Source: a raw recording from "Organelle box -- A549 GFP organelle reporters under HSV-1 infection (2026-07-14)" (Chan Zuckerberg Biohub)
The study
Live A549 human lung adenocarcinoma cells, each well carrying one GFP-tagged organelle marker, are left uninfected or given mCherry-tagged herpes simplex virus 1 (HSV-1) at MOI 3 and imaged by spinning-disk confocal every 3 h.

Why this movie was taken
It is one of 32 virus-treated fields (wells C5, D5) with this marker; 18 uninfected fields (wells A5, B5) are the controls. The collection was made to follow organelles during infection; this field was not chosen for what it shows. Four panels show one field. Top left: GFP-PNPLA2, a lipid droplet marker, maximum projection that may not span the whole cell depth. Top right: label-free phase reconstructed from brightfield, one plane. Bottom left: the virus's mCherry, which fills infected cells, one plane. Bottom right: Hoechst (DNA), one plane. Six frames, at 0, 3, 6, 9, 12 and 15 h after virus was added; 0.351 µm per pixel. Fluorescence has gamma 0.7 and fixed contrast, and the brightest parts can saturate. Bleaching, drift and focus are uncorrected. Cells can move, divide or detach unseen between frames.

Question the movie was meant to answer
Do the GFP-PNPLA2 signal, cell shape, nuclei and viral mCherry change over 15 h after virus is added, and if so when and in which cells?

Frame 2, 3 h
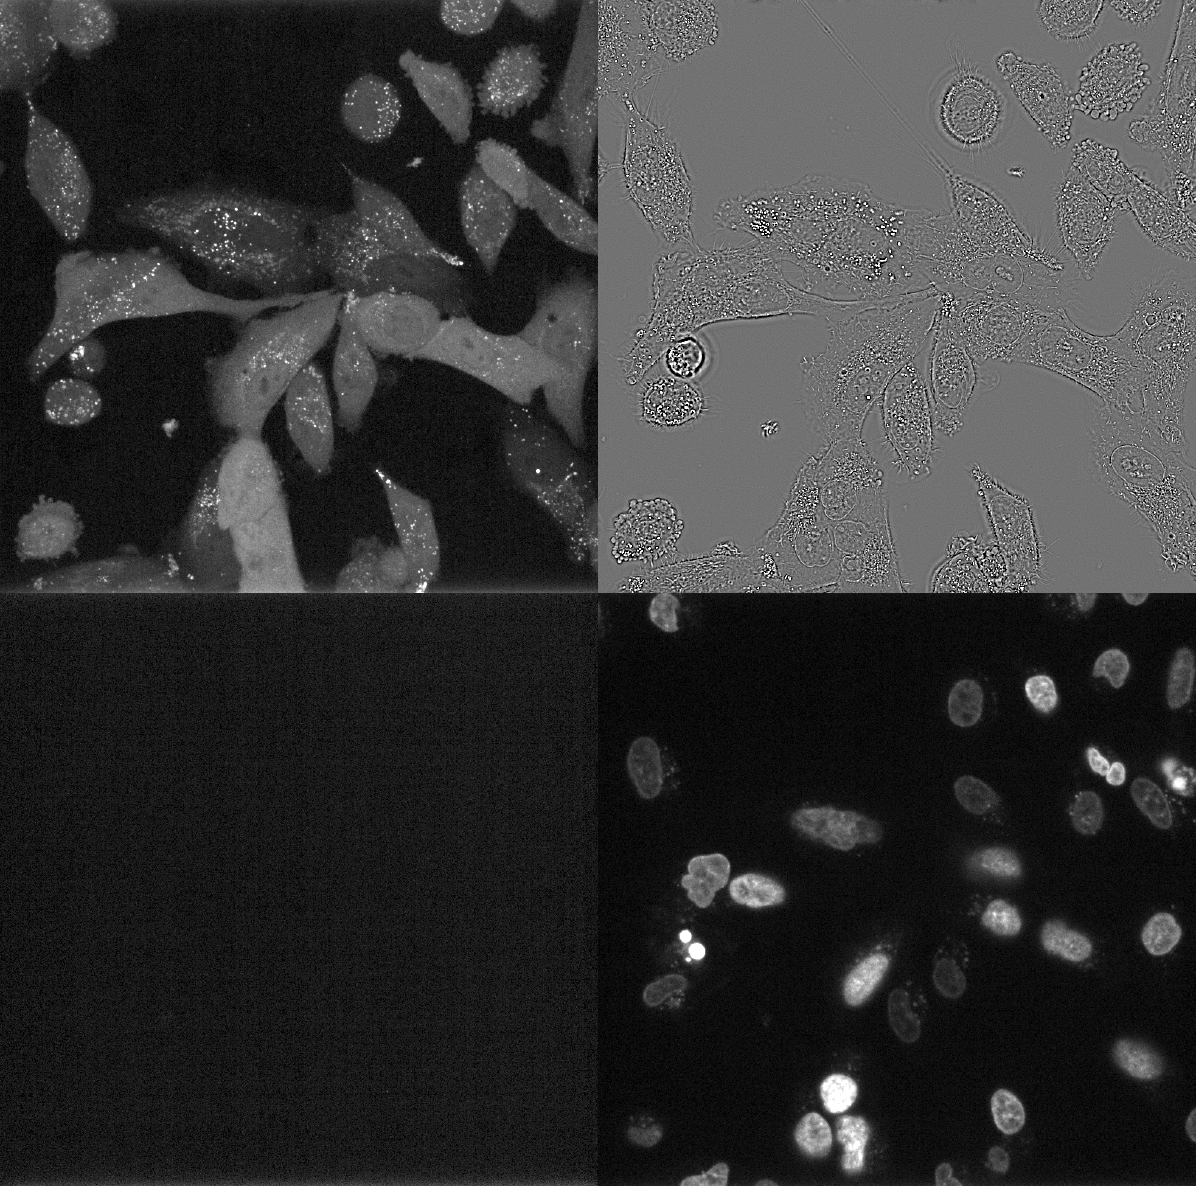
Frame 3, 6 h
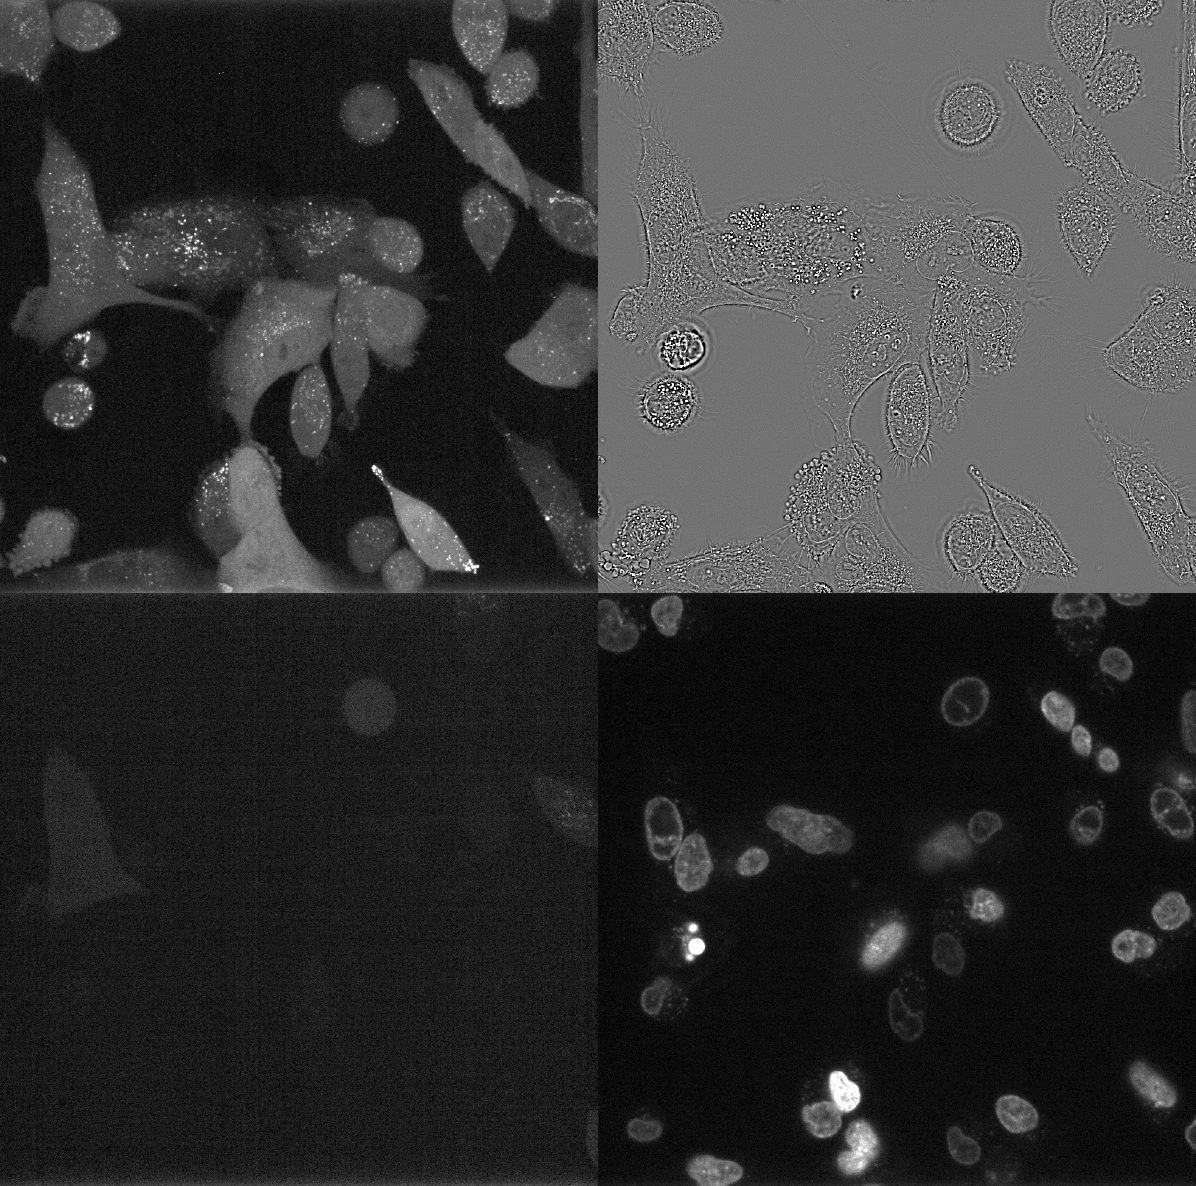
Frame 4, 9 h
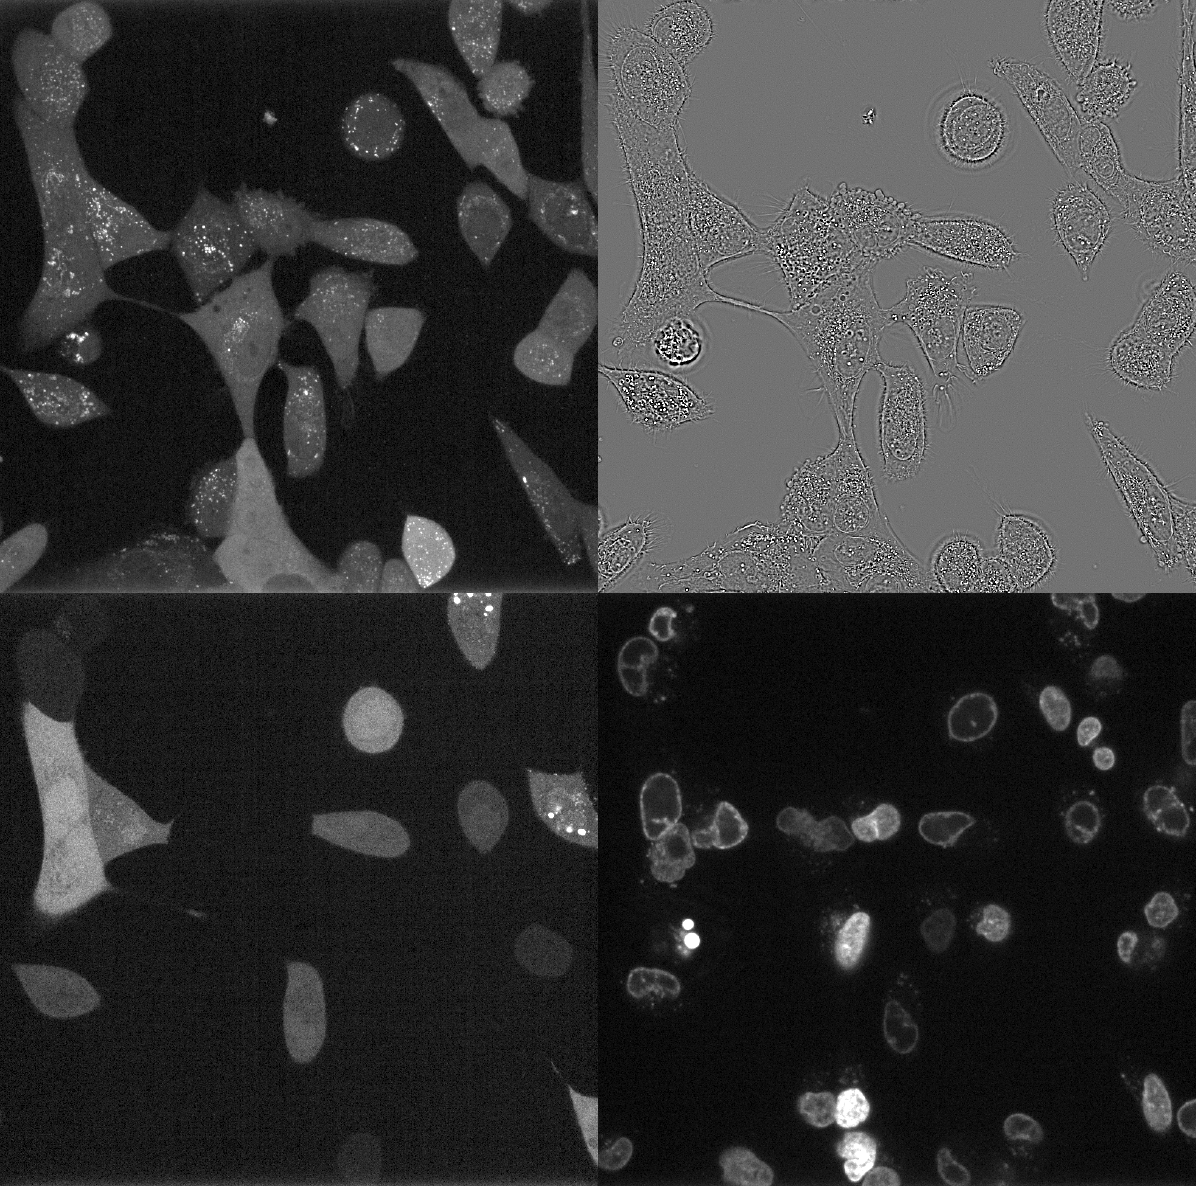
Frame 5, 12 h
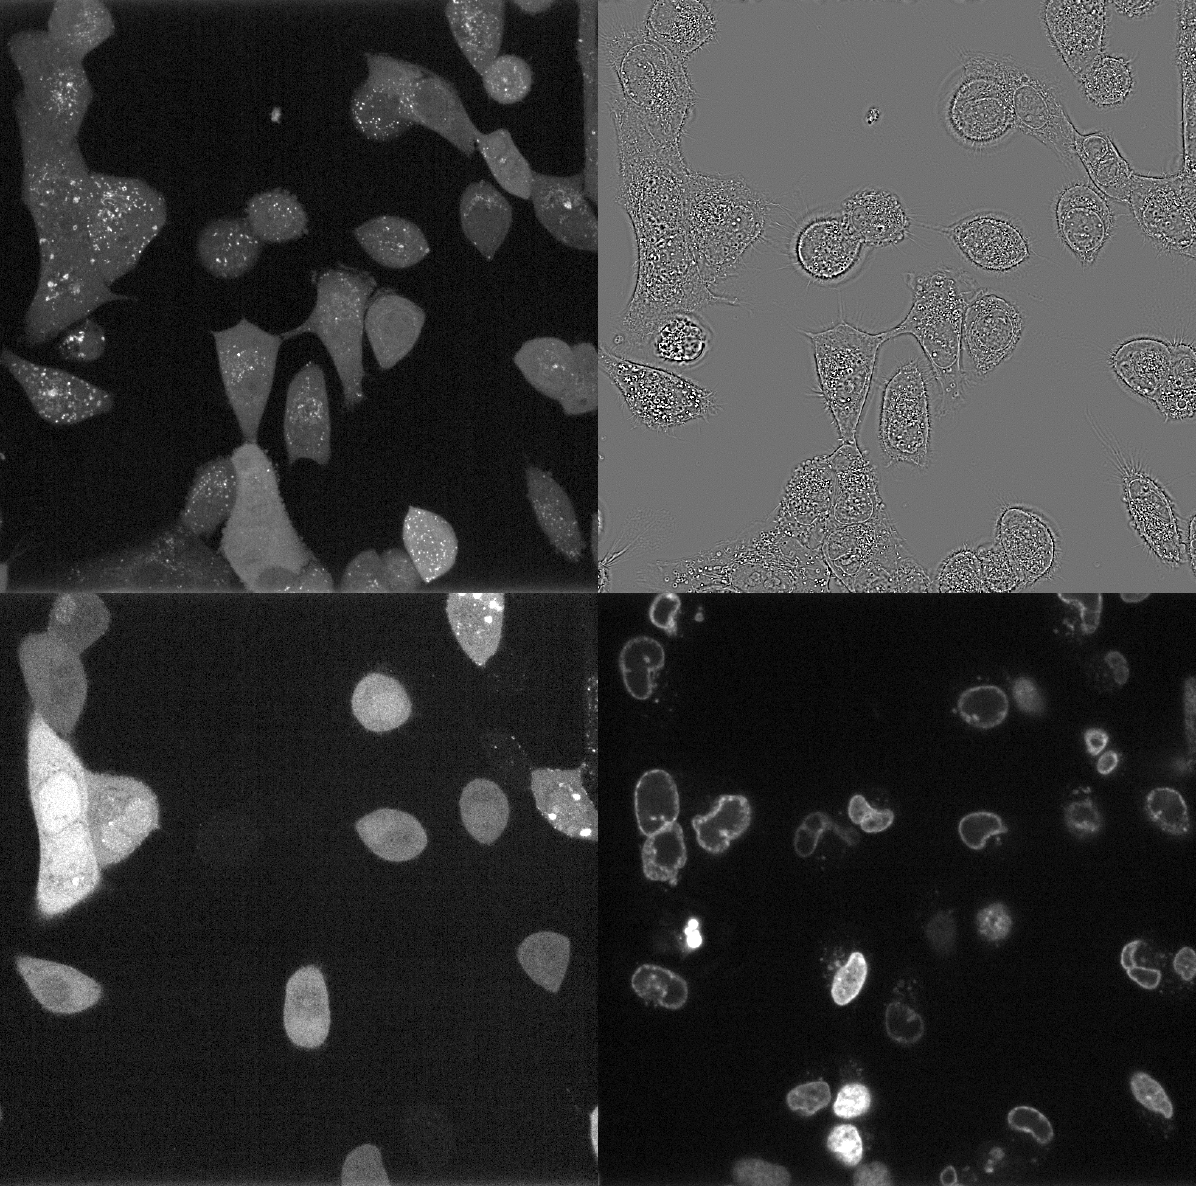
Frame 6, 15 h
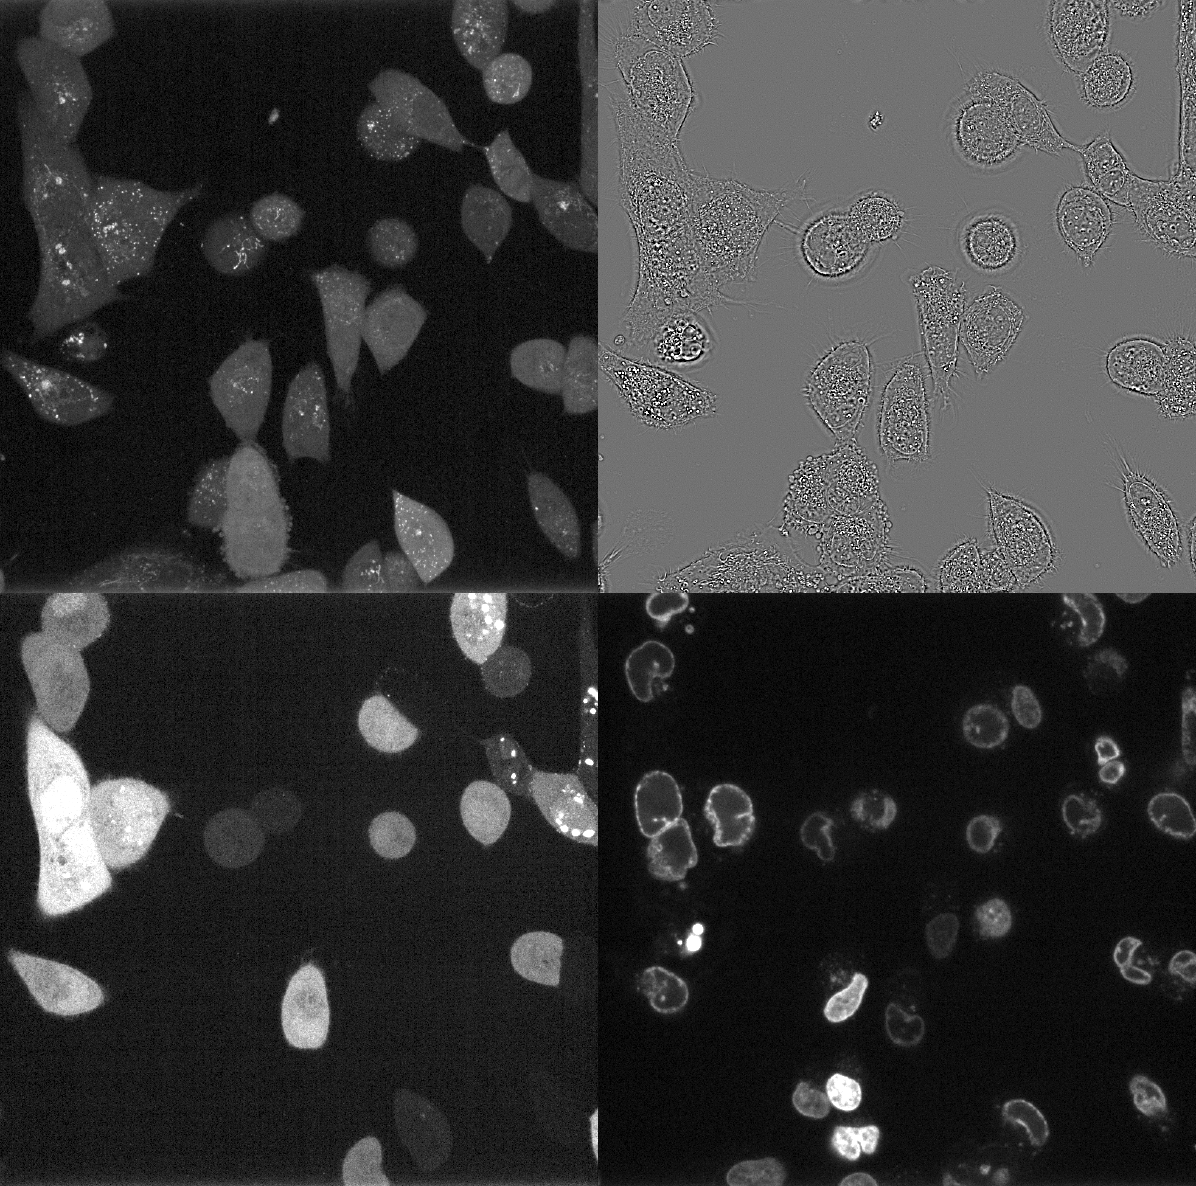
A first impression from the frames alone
Host DNA moves to the nuclear rim before viral mCherry is detectable. Seen: the bottom cell has rim-like DNA at 9 h without mCherry, is barely positive at 12 h and clearer at 15 h. The mid-field cell probably has a rim at 6 h and mCherry at 9 h. Known: HSV-1 replication compartments displace host chromatin. Inference: nuclear shape may mark infection up to one or two imaging intervals before the reporter, so reporter-negative cells are not necessarily uninfected. Reporter maturation time, promoter class or the detection threshold could explain the lag.

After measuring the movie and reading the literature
Nuclear DNA rims sometimes precede the virus reporter
In 8 of 31 tracked nuclei from four herpes-infected fields, a nuclear rim of DNA was scored at least one 3-hour frame before the virus's red reporter, but in 19 others the two came together, the red came first, or the red appeared with no clear rim, so a rim is at most an occasional early sign and an ordinary reporter delay could explain it.

The decisive tests cannot be run here: there is no marker of viral replication, no inhibitor, and frames are 3 h apart. What follows is an ordering of two signals, not a mechanism.

Herpes simplex virus builds replication compartments that push host DNA to the nuclear edge, so a Hoechst ring is expected in infected cells. Does it appear before the viral mCherry?

In the bottom bright-GFP cell, modestly. Its nucleus is ordinary to 6 h, has a partial crescent rim at 9 h (rim index 1.11) with mCherry at background (1.7 units, z 1.7), then a full rim (2.07) with mCherry 17 at 12 h. That is one frame, not two. The mid-field cell has a rim at 6 h (1.39), but faint mCherry may already be there (z 4.8), and two rimmed neighbours clearly carry some. Part of the apparent lag is display contrast.

Across four infected and two control movies, rims in mCherry-negative nuclei numbered 0/82 v 1/44 at 0 h, 16/96 v 0/39 at 3 h and 14/62 v 0/47 at 6 h. Focus is the main threat. With sharp nuclei only, 6 h remains (12/34 v 0/11, p=0.02), but 3 h and 9 h do not reach significance, nor does 6 h under stricter focus or with mCherry <3 (p=0.08). The 0 h null is weak because those frames are blurry. My semi-blind scoring gave 9/45 v 0/16 (p=0.10).

Rimmed negative nuclei at 6 h turned positive by 9 h more often (6/10 v 9/41, p=0.047, uncorrected), yet 9 of 15 that turned had no rim. In 31 tracks, the rim came first in 8, in the same frame in 6, mCherry first in 5, and mCherry without a rim in 8; two of the eight rim-first crossings were transient.

The best reading, at about 60%, is early chromatin displacement while the reporter is still accumulating. Focus and thin, dim nuclei are the main rival. The reporter promoter is not stated.

The nearest paper, PMC6832731, already shows compartments at 2-4 h with concurrent Hoechst marginalization, using an immediate-early marker. Reporter onset varying by hours is also known. What remains is a per-cell order in a minority of A549 nuclei in two wells. The modest practical point is that mCherry-negative cells in these infected fields, notably at 6 h, cannot be assumed uninfected.

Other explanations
1. mCherry already present but faint at the rim frame (about 50% as contributor, overlaps the best explanation). For: the mid-field cell and two neighbours at 6 h. Against: bottom cell at 9 h (1.7, z 1.7) and field_D_5_6 x493 y132, which at 6 h has rim 1.41 and mCherry -0.2, then 2.51 and 67 at 9 h; but that nucleus's surrounding ring is 3.1 units, so even it is not perfectly clean.
2. Focus or thin, dim nuclei (about 30% as main cause). For: infected wells had more in-focus negative nuclei at 3 h (45/96) than controls (4/39); 0 h frames are blurry, so the 0 h null is weak (in focus 0/25 v 1/12); rimmed nuclei are dim (core 29-67 units); a control nucleus reached 1.55. Against: 6 h excess after one focus match. Matching for Hoechst brightness was not run.
3. Cell shrinkage or rounding (about 10%). For: bottom nucleus shrank 1508 to 1093 px at 9 h. Against: at 12 h it re-expanded to 1388 px with a stronger rim.
4. Tracking error across 3 h gaps: about 5% for the bottom cell (bright GFP), higher for automated tracks; one track reads mCherry-positive at 3 h, probably an error.
5. Bystander or abortive response: not tested, about 5%. One track was rimmed and never positive.

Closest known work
Nearest: PMC6832731 (opened, passages read): live Hoechst with EYFP-ICP4 HSV-1; ICP4 foci at 2 hpi, larger compartments around 4 hpi, concurrent with chromatin marginalization. Same: host chromatin moves to the rim in living cells. Differs: cells are identified by an immediate-early protein, so rim before reporter is not examined.
PMC8673650 (opened, passages): Hoechst marginalization at 4, 8, 12 hpi with VP26-mCherry, spinning disk; no per-cell onset order in the passages read.
PMC5671993 (opened, passages): Hoechst-tracked cells, CMV-driven mCherry onset varies by more than 3 h; replication compartments by FISH at 4 h; no rim timing in the passages read.
PMC10542126 (opened, passages): immediate-early YFP at 3.3 h, late VP26-mCherry at 9.4 h in neurons at the highest dose; promoter class delays a reporter by hours.
PMC7948757 (opened, passages): ICP0/gC reporter staging; cells without viral protein counted as non-infected.
PMC5676043 (opened, passages): host RPAP3 falls before viral CFP, an analogous host change before a reporter.
PMC5378911 (search abstract only): late marginalized chromatin.
Left as new: only the per-cell order of Hoechst rim and mCherry in A549, found in a minority of tracks.

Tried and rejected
Rejected: a two-frame lead in the bottom cell (rim 0.79 at 6 h); rim-first as a rule (8/31). Raised contrast found hidden mCherry in the mid-field cell and two neighbours at 6 h, not in the bottom cell at 9 h. Semi-blind scoring of shuffled 6 h mCherry-negative nuclei: 9/45 infected v 0/16 control, p=0.10, not significant; two of those nine had rim index 1.02 and 0.73, so eye and index disagree at times. The block-noise estimate failed near the bottom edge (no blocks).
Not run, call limit reached: threshold-swept onset order, control-track rim crossings, Hoechst-brightness matching, movie-stratified prediction test, the remaining 28 infected and 16 control fields. Not runnable: replication-compartment label, polymerase inhibitor, 20-30 min imaging.
Image processing: Hoechst and mCherry are single planes, so projection cannot make the rim or hide mCherry by averaging, but plane position can make a rim. Size reduction, 8-bit gamma display, black-point clipping and AVI compression can hide very faint mCherry; raw data would be needed. 3 h sampling can create or hide the order.

